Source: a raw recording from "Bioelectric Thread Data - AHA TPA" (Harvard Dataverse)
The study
The authors seed fibrin threads with human iPSC-derived cardiomyocytes (WTC-GCaMP6f line), intending the threads to carry excitation between pieces of heart tissue. The protocol uses Matrigel-coated threads and adds 5% human cardiac fibroblasts. Fabrication conditions such as cell purity and density are varied.

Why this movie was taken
It is one of several raw culture videos documenting threads at different days after seeding, with purified or unpurified cardiomyocytes. This one shows a thread with unpurified cells, day 1 after seeding. It is a single brightfield view converted to grey; no marker is imaged, so calcium is not reported. No stimulation is recorded, and whether a contraction blocker was used is not recorded. It was filmed through a microscope with a consumer camera at 29.97 frames/s; every second frame is kept (302 frames, 66.7 ms apart, 0-20.09 s, the whole recording). Frames are shrunk from 1920x1080 to 640x360, with one fixed contrast and gamma 0.7. There is no scale bar and the µm per pixel is unknown. Whole-field shifts may be stage or camera shake.

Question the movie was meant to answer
What do the thread and its cells look like one day after seeding, and is there any movement over the recording?

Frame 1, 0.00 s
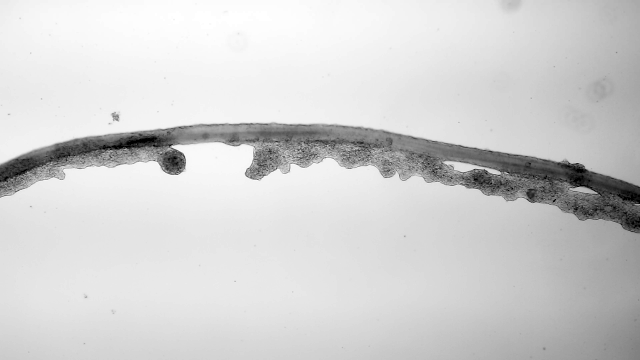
A day after seeding, the cells have joined into tissue, but they cover the fibrin thread unevenly. The thread is the smooth, dense cord, a polymerised protein scaffold whose Matrigel coating offers laminin and collagen for integrins to grip. The mix should include iPSC-derived cardiomyocytes, the non-myocytes left by skipping purification, and about 5% cardiac fibroblasts if the standard protocol was followed; brightfield cannot tell them apart.

The cells form a thick, granular band along one flank, probably because they settled there during seeding. A stretch near the middle is almost bare, with a rounded clump at one edge and a blunt lobe at the other. The scalloped free margin and smooth-edged openings where the band spans clear of the thread suggest that cells adhere to one another and pull the layer together, though patchy seeding could also leave gaps.

In other cultures, immature iPSC cardiomyocytes beat spontaneously: membrane depolarisation triggers calcium release, myofibrils shorten, and gap junctions pass excitation between neighbours. The movie tests whether this band shortens and tugs the thread, and whether its parts move together. The bare stretch could interrupt conduction. One still frame cannot show beating, and motion would report contraction, not calcium or voltage.

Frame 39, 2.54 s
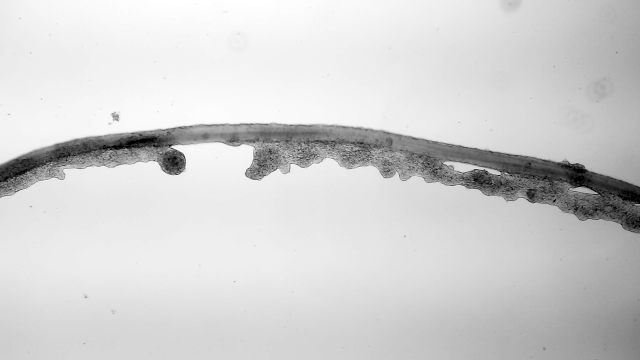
The tissue stays mechanically quiet over these 2.5 s: no contraction large enough to see shortens the band or bends the thread. The rounded clump and the blunt lobe keep the same distance across the bare stretch. The openings between band and thread also keep their outlines, and these thin, freely spanning strips are where a tug should show most easily.

This does not mean the cardiomyocytes are silent. In other cultures, cells dissociated for seeding often need a day or more to rebuild myofibrils and cell junctions before they beat together, so these cells may be excitable but weak or uncoordinated. Non-myocytes could dilute the force, the fibrin could resist it, or a contraction blocker could have been used. A slow spontaneous rhythm could also have its next beat after this interval, and a brief, small twitch could be missed at this magnification. The steady outlines fit constant resting tension, but do not measure it.

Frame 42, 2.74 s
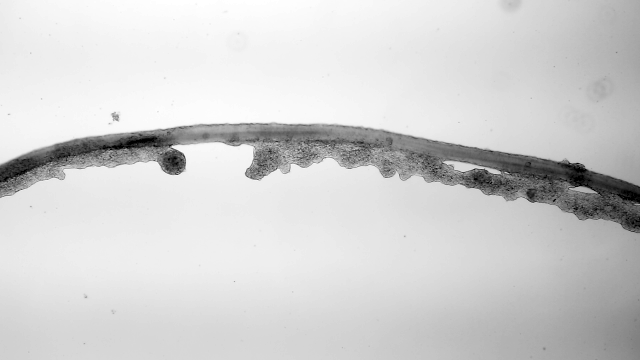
The tissue rests through 2.67 s and makes its first small move at 2.74 s, probably the start of a contraction. The middle and far thread, with the band beside them, lift toward the bare flank by about 4% of the thread's width, several times their resting jitter. The near end has barely moved, the rounded clump and the lobe hold their spacing across the bare stretch, and loose particles stay put, so a shift of the whole field is unlikely.

In other iPSC-cardiomyocyte cultures, a twitch takes a few tenths of a second to shorten and relax, so one small step would be only its first moment, when calcium has just begun to recruit crossbridges. The step is too small to be told by eye from fluid movement or an outside pull; a steady rise followed by a return would favour a beat. That the far part moves first does not locate the excitation, because a stiff thread can carry a pull from elsewhere, and electrical activity is untested.

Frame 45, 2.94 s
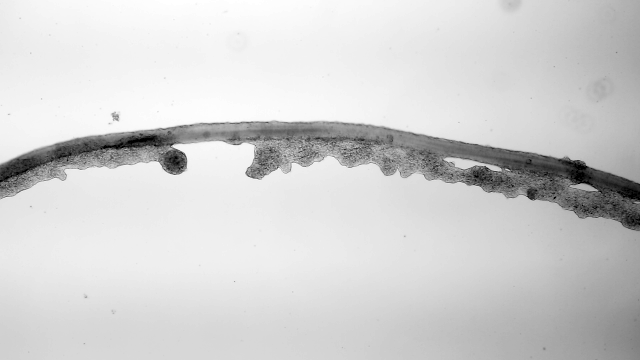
The tissue now moves clearly, probably in the rising phase of a contraction. Thread and band bow together toward the bare flank in steps that all go one way, reaching about a quarter of the thread's width at 2.94 s, while loose particles around them stay put, so camera or stage shake is unlikely. The bow is large along the middle and the far band and weaker at the near end, where the band mainly slides along the thread. The rounded clump slides toward the blunt lobe, the lobe moves the same way by less, and a small gap becomes clearer at the end of the longer opening, where the band meets the thread.

The band lies on the concave side, so if its cardiomyocytes shorten while the fibrin resists, the pair should curve more, as seen here. Actomyosin force is probably reaching the thread through cell junctions and integrins. A pull from outside the field or fluid flow could also bend it; recoil and repetition would favour beating. Where excitation began cannot be told.

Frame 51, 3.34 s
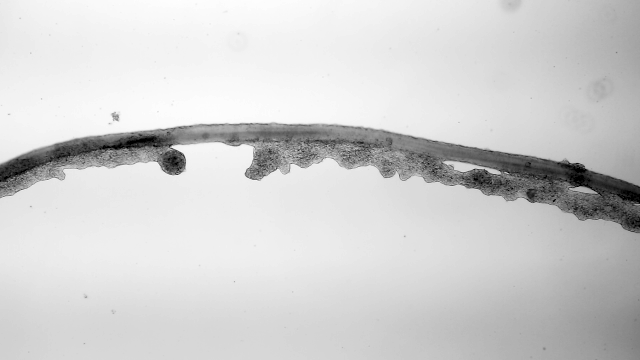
The tissue is probably relaxing from a twitch, with the fibrin springing back as the cardiomyocytes release it. The bow peaks at 3.00 s, just after the last note. Middle and far thread and band then sink back toward the cell-covered flank, with about 85% of the bow gone by 3.34 s, while loose particles stay put. The rounded clump slides back along the thread, the lobe follows the same way, and the small gap at the end of the longer opening narrows again. The far band's dark inclusion also changes in definition, so the tissue there may be thickening, thinning or tilting.

This recoil strengthens the beating reading and argues against a lasting pull. In cardiomyocytes generally, SERCA and sodium–calcium exchange clear calcium, so crossbridges detach; the bent fibrin could then supply the restoring force. The rise took about 0.3 s and the return is still unfinished after the same time again, which fits this order of events. A brief pull from outside the field remains possible until the cycle repeats.

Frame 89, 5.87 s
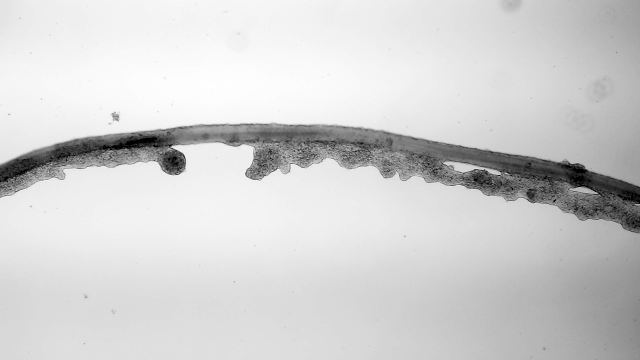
The tissue completes its relaxation and then stays at rest, as expected of cardiomyocytes in diastole between slow beats. The last tenth or so of the bow settles out between 3.34 and about 3.55 s, as a short slow tail. From then to 5.87 s the thread's curve, the spacing of the rounded clump and blunt lobe, and both openings hold steady, and the fibrin shows no visible further creep.

No second bow appears. If the first was a beat, the next is at least about 2.9 s after its peak, unless a much weaker twitch went unseen. That is slow compared with many iPSC-cardiomyocyte cultures: on other fibrin microthreads, pluripotent-stem-cell cardiomyocytes beat at about 0.84 Hz a week after seeding (PMC6004416). Recovery from dissociation, non-myocytes loading the pacemaking cells electrically, or cooling on the microscope could each slow the rhythm, but none is tested here. Quiet periods on both sides fit a brief twitch with full relaxation, but a single external tug is still not excluded until the motion repeats.

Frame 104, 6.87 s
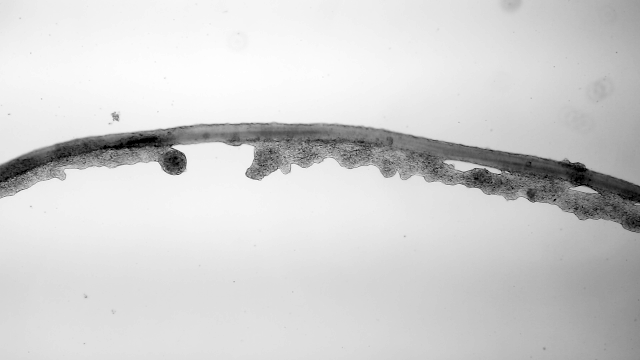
The tissue is starting to contract again, which makes spontaneous beating the best explanation for the first bow. It stays at rest through 6.74 s. By 6.87 s the middle and far thread have risen slightly toward the bare flank, the rounded clump has slid toward the blunt lobe, and the small gap at the end of the longer opening is clearer, while loose particles stay put. The movement is small, but it matches the first bow in direction and places, as expected if the same cardiomyocytes are pulling on the same attachments.

The two onsets are about 4.1 s apart, roughly 15 beats per minute if the rhythm is regular; one interval cannot show that. Probably a group of pacemaking cells depolarises slowly to threshold during the long rest, then calcium release restarts crossbridge cycling. A single accidental tug now looks unlikely, though the driving cells could lie outside the field. Recoil of this bow would complete the match.

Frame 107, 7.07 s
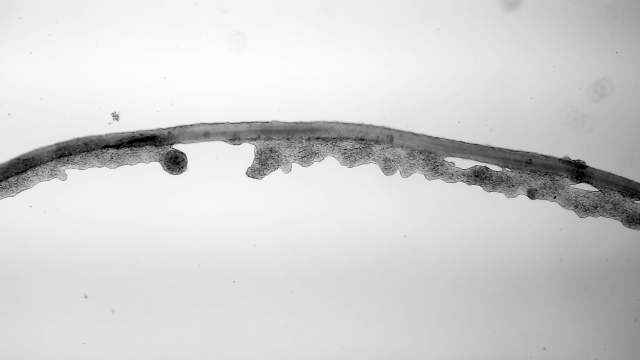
The tissue goes on contracting through 7.07 s, confirming that the small movement at 6.87 s was the start of a second twitch. Middle and far thread and band rise together in successive steps toward the bare flank, while the loose particles stay put. The near band and rounded clump slide along the thread toward the lobe, and the small gap at the end of the longer opening becomes clearer. The slide now runs slightly ahead of the bow, by about 0.04 s, whereas in the first twitch the bow was slightly ahead; the parts of this tissue, or tissue beyond the field, may therefore not shorten in quite the same order each time.

The longer opening keeps nearly its shape, so much of the force goes into bending the thread and band as a unit. The smaller opening near the far clump widens by about a sixth, because the thread edge rises more than the band edge, as a bowstring stands off further from a bow that bends more. Crossbridges are probably still cycling while cytosolic calcium stays raised, loading the fibrin elastically. No recoil is visible yet, so peak and relaxation remain to be seen.

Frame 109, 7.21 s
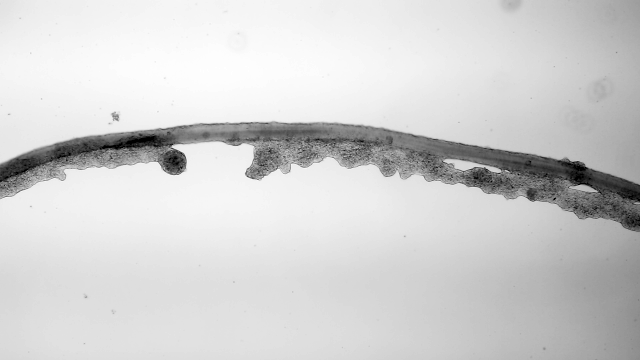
The tissue has passed the peak of its second twitch and begun to relax. The bow is greatest at about 7.07 s. By 7.14 s the middle and far thread and band are already sinking toward the cell-covered flank, and by 7.21 s nearly half of the bow is gone, while loose particles stay put. The rounded clump slides back along the thread and the blunt lobe slides with it, so their spacing changes very little. The small opening near the far clump, widened at the peak, should narrow as the thread settles back on the band, but thread and band still move largely as a unit.

This supplies the missing recoil, so repeated beating now explains both events far better than a stray tug. Cytosolic calcium is probably falling and crossbridges detaching, which lets the bent fibrin give back its stored elastic energy. The two peaks lie about 4.1 s apart, agreeing with the onset interval. The tissue has not reached its resting position by 7.21 s, so full relaxation remains to be seen.

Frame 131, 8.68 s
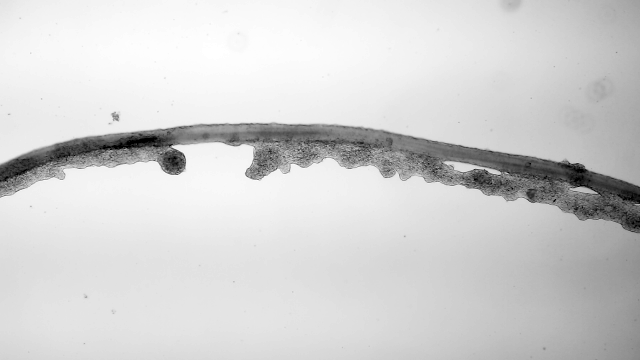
The tissue finishes relaxing and returns to diastole, completing a second twitch much like the first. The remaining recoil is over by about 7.5 s: the middle and far thread and band settle toward the cell-covered flank, while loose particles stay put. Along its length the tissue first slides slightly past its resting place, then creeps back over the next few tenths of a second and stays at rest through 8.68 s. The small gap at the end of the longer opening narrows, and the far band's dark inclusion loses definition, as after the first beat.

The rise took roughly 0.3 s and the return about 0.45 s, so the cells spend most of the roughly 4 s cycle at rest. Calcium has probably been cleared enough for crossbridges to detach, and the fibrin recoils elastically without visible lasting set; the slight overshoot suggests that some tissue lets go earlier than the rest, or that fluid drag delays the final settling. The pacemaking cells should now be depolarising slowly, though brightfield cannot show it. A regular rhythm predicts another onset near 10.9 s.

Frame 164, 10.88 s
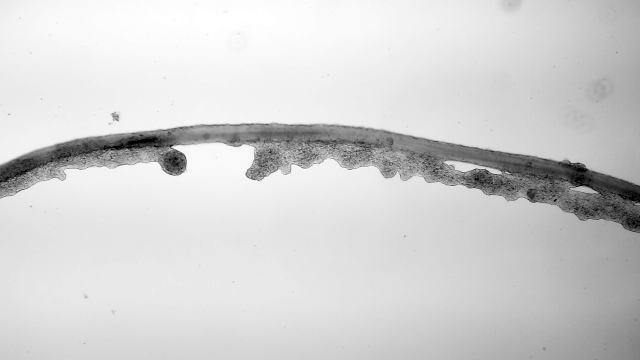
The tissue rests through 10.68 s and is starting a third twitch by 10.88 s, close to the predicted time. It begins differently from the first: the whole visible tissue, near band, rounded clump, blunt lobe and far band alike, slides together along the thread in the clump-to-lobe direction, by about 4 to 5% of the thread's width, while loose particles stay put. The near end and lobe also dip very slightly toward the cell-covered flank, and the upward bow has only just begun in the far thread.

The second and third onsets lie about 4 s apart, close to the previous interval, which favours one steady pacemaking source, probably cells drifting slowly to threshold and then setting off calcium release and crossbridge cycling. Because the slide is shared along the whole field, it does not show that excitation began at the near end; tissue beyond either edge of the view could be pulling the stiff thread before the visible band shortens. A full bow and recoil should follow if this is a beat.

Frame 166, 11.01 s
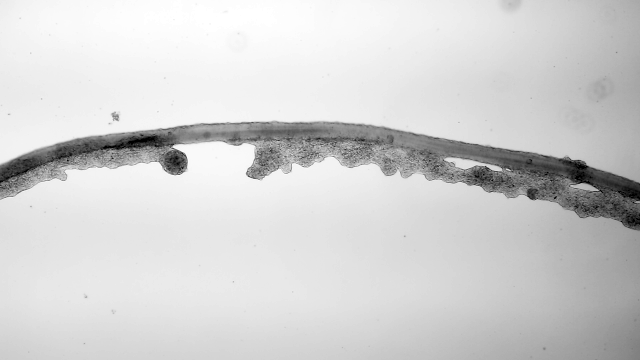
The tissue is now clearly contracting, so the slight shift at 10.88 s was the start of a third twitch. The middle and far thread rise with their band toward the bare flank, in two similar steps over 0.13 s, while loose particles stay put. The near band and rounded clump slide further along the thread toward the blunt lobe, and that slide is nearly complete while the bow is still growing, a lead of almost 0.1 s. In the far band, the dark inclusion becomes more distinct and the small gap at the end of the longer opening becomes clearer, as in the second beat.

The longer opening travels with little change in shape, so force again goes mainly into bending thread and band together, while the small opening by the far clump widens slightly as the thread draws away from the band. Three rises roughly 4 s apart, with the same final direction, support a steady rhythm near 15 beats per minute. The changing lead of the slide over the bow suggests that at least two contracting regions, one perhaps outside the field, follow the same pacing but with small variable delays. No recoil is visible yet, so the peak cannot be fixed.

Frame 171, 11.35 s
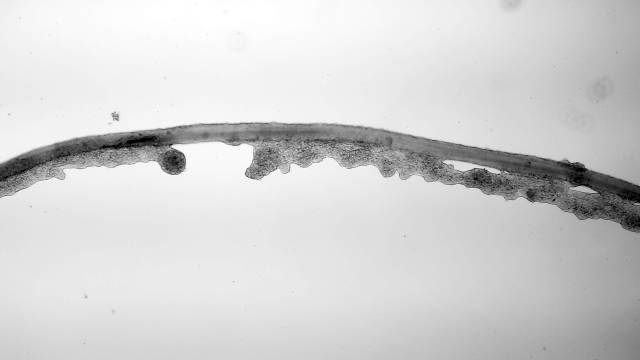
The tissue reaches the peak of its third twitch and relaxes, so this beat repeats the full cycle of the previous two. The far thread and band rise by about another fifth and are highest at 11.08 s. They then sink toward the cell-covered flank through 11.35 s, when about a quarter of the bow remains, while loose particles stay put. The rounded clump slides back along the thread, but the blunt lobe shifts the same way, so much of this is shared recoil rather than the bare stretch lengthening. The slide is already back at its resting position by 11.35 s, so it ends before the bow, just as it began before it. The small gap at the end of the longer opening narrows again, and the dark inclusion loses definition.

The three peaks lie about 4 s apart, which strengthens the case for steady pacing, probably by spontaneously depolarising cardiomyocytes; unrecorded stimulation is not excluded. Falling calcium is probably letting crossbridges detach while the bent fibrin drives the return. Whether the tissue has fully reached rest needs later frames.

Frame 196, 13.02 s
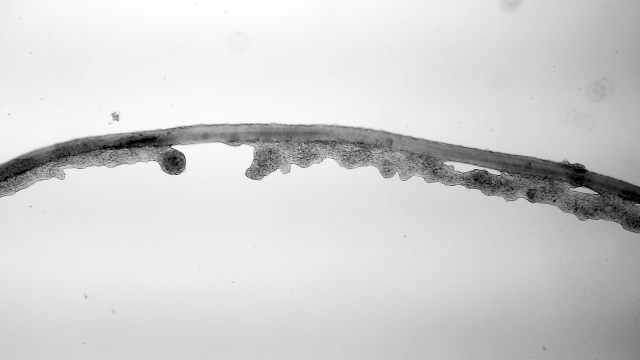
The tissue completes its third relaxation and stays in diastole. The last quarter of the bow carries the middle and far thread and band toward the cell-covered flank and is nearly all gone by 11.61 s. They then hold steady through 13.02 s while loose particles stay put. Both openings keep their resting outlines, and the rounded clump and blunt lobe keep their spacing across the bare stretch.

That puts the return at roughly 0.5 s after the peak, much like the second beat. The fibrin thread again shows no visible lasting set, and the cells' attachments show no visible slip, so the cardiomyocytes probably start each beat from nearly the same length and load. No extra twitch interrupts this rest, which fits one dominant pacemaking source rather than several groups beating at their own rates, though weak local twitches could be missed.

Pacemaking cells are probably drifting back toward threshold, unseen in brightfield. If the rhythm holds, the next onset should come near 14.7 to 15 s.

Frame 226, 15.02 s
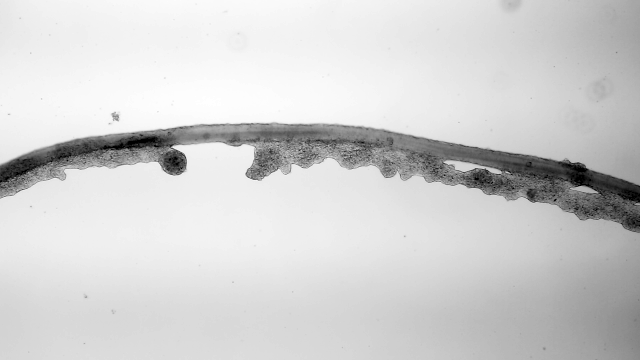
The tissue stays in diastole through 14.88 s and is starting a fourth twitch by 15.02 s, within or very close to the predicted window. As in the third beat, the whole tissue first slides together along the thread in the clump-to-lobe direction, at 14.95 s, with almost no bow. By 15.02 s the near band is about halfway along its usual slide, while the far thread has risen only about a quarter as far as in the earlier beats; loose particles stay put. Contraction is therefore only beginning.

From the first onset to this one is about 12.2 s over three cycles, a mean of roughly 4.1 s or 15 beats per minute. That regularity points to one stable pacing source, probably cardiomyocytes depolarising spontaneously to threshold, though its location is hidden and unrecorded pacing is still possible. The fully quiet rest again shows no independent beating large enough to see. The early slide is shared by near and far parts, so it points to a pull on the whole thread, perhaps from tissue beyond the field, rather than to a visible starting site; a full bow and recoil should follow.

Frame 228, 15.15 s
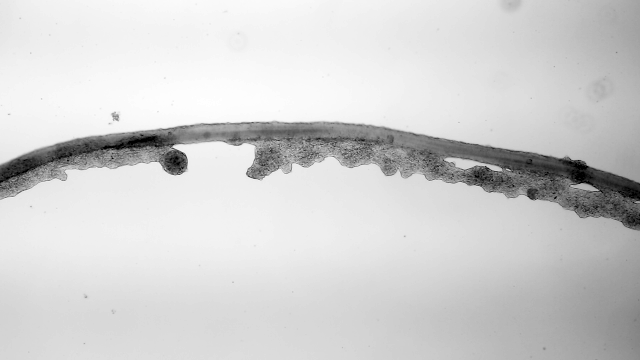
The tissue keeps contracting, so the small bow at 15.02 s was the start of a fourth twitch. Middle and far thread and band rise further toward the bare flank in two small steps of similar size, while loose particles stay put. The rounded clump slides slightly along the thread toward the blunt lobe, but the lobe also shifts a little the same way, so the bare stretch itself shortens little, if at all. The small gap at the end of the longer opening becomes clearer and the dark inclusion sharpens, as in earlier beats.

Each pacemaking discharge therefore still seems to recruit much the same cardiomyocytes, with calcium probably still high and crossbridges cycling as they bend the fibrin. The similar pattern gives no obvious sign of fatigue or slipping attachments over four beats, though force is not measured. Recoil has not begun; peaks about 4 s apart would put this one near 15.1 to 15.2 s.

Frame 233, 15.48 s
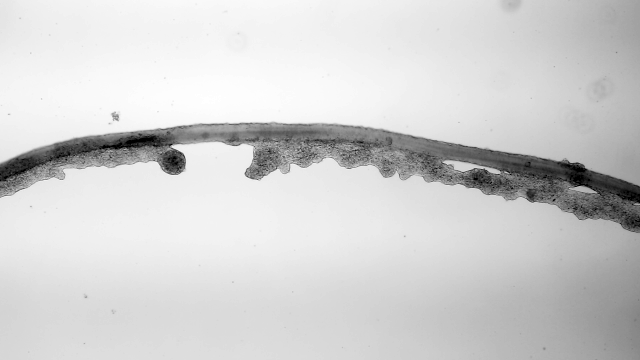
The tissue reaches the peak of its fourth twitch at about 15.22 s, as the 4 s rhythm predicted, and then relaxes. The bow is sharp rather than held: it is still rising at 15.15 s and has lost about a sixth of its height by 15.28 s. The middle and far thread and band then sink toward the cell-covered flank through 15.48 s, when about a quarter of the bow remains, while loose particles stay put. The rounded clump slides back along the thread, and the blunt lobe goes with it by nearly as much. The small gap at the end of the longer opening narrows, and the dark inclusion fades.

The single sharp turn suggests that active force begins to fall almost as soon as it meets the bent fibrin's elastic resistance, as in a brief twitch rather than a sustained contraction. As calcium falls and crossbridges detach, the fibrin wins. Four peaks about 4 s apart, with similar height, strengthen the case for one steady pacing source that recruits much the same cells, though unrecorded stimulation remains possible. Return to full rest is not yet established.

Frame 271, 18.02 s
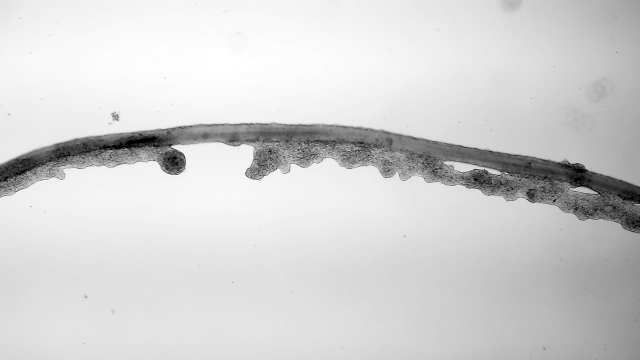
The tissue finishes its fourth relaxation and stays in diastole. The last quarter of the bow brings the far thread and band toward the cell-covered flank by about 15.7 s, and they then hold steady through 18.02 s while loose particles stay put. The rounded clump and blunt lobe keep their spacing, and both openings keep their outlines.

Return to rest is therefore complete about 0.5 s after the peak, as in the earlier beats, so relaxation shows no clear change in speed. Four loading cycles have left no visible set in the fibrin and no detached band, so the cells' adhesions are probably holding at these forces.

The quiet rest again lacks any visible extra twitch, as expected if one pacing source dominates. In the cardiomyocytes, calcium is probably low while the pacemaking cells drift toward threshold, unseen here. The rhythm predicts a fifth onset near 18.8 to 19.1 s, before the recording ends.

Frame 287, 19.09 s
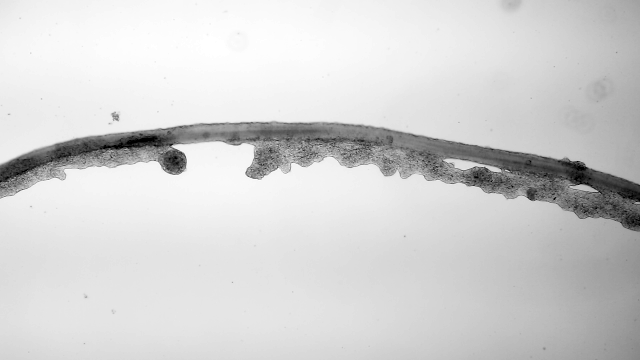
The tissue stays in diastole through 18.89 s and is well into a fifth twitch by 19.09 s, with its onset just before 19.0 s, inside the predicted window. Middle and far thread and band have risen together toward the bare flank, while loose particles stay put. The rounded clump has edged along the thread toward the blunt lobe, the small gap at the end of the longer opening is clearer, and the far band's dark inclusion is more distinct. Slide and bow start almost together here, as in the first beat and unlike the third and fourth.

Four cycles now span about 16.2 s, a mean near 4.1 s or 15 beats per minute. In iPSC cardiomyocytes generally, coupled membrane and calcium clocks drive the beat: inward HCN current and spontaneous local calcium releases help carry the membrane to threshold (PMC8245366, PMC13466060). A stable balance of these in one dominant group could set such a rhythm. External pacing at exactly 0.25 Hz would span 16.0 s, so it fits less well, but another unrecorded rate is not excluded. Peak and recoil have not yet been seen for this beat.

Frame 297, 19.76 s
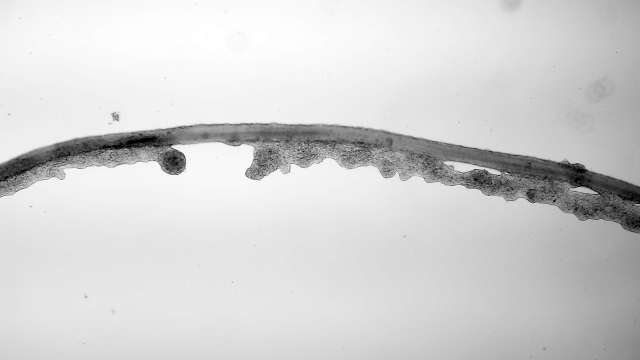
The tissue peaks in its fifth twitch at about 19.22 s and relaxes, completing another beat. The middle and far thread and band are still close to their highest at 19.29 s. They sink most of the way toward the cell-covered flank by 19.42 s, with only slight settling through 19.76 s, while loose particles stay put. The rounded clump eases back along the thread, the dark inclusion fades and the nearby speck sharpens, as in earlier beats.

The fast fall followed by a slow tail fits crossbridges detaching as calcium drops while the fibrin recoils, with viscous drag or residual crossbridges probably slowing the end. Five peaks now span about 16.2 s, again a mean near 4 s, so one dominant pacing source remains likely, though external pacing is not excluded.

Even unpurified cells can therefore move this thread rhythmically after one day. Whether excitation crosses the bare stretch remains untested, because the thread could carry motion passively.

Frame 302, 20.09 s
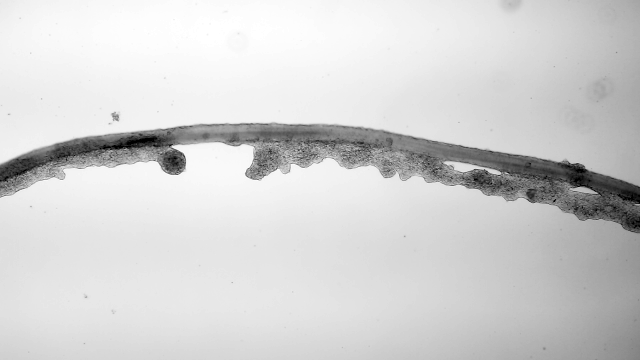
The tissue is back in diastole and stays there to the end of the recording. Middle and far thread and band, both openings, and the spacing of the rounded clump and blunt lobe hold steady from 19.76 to 20.09 s, with no movement beyond frame-to-frame flicker. The fifth relaxation was therefore essentially complete by 19.76 s, about 0.5 s after its peak and in line with earlier beats. Calcium is probably low again and most crossbridges detached, while the pacemaking cells begin their slow drift to threshold. At this rhythm the next onset would fall near 23 s, after the movie ends.

One day after seeding, then, the unevenly covered thread bends about every 4 s, five times in all, and recoils each time without visible lasting set. Spontaneous beating of the cardiomyocytes is the best explanation. Locating the pacing source, or showing that excitation crosses the bare stretch, would need calcium or voltage imaging.

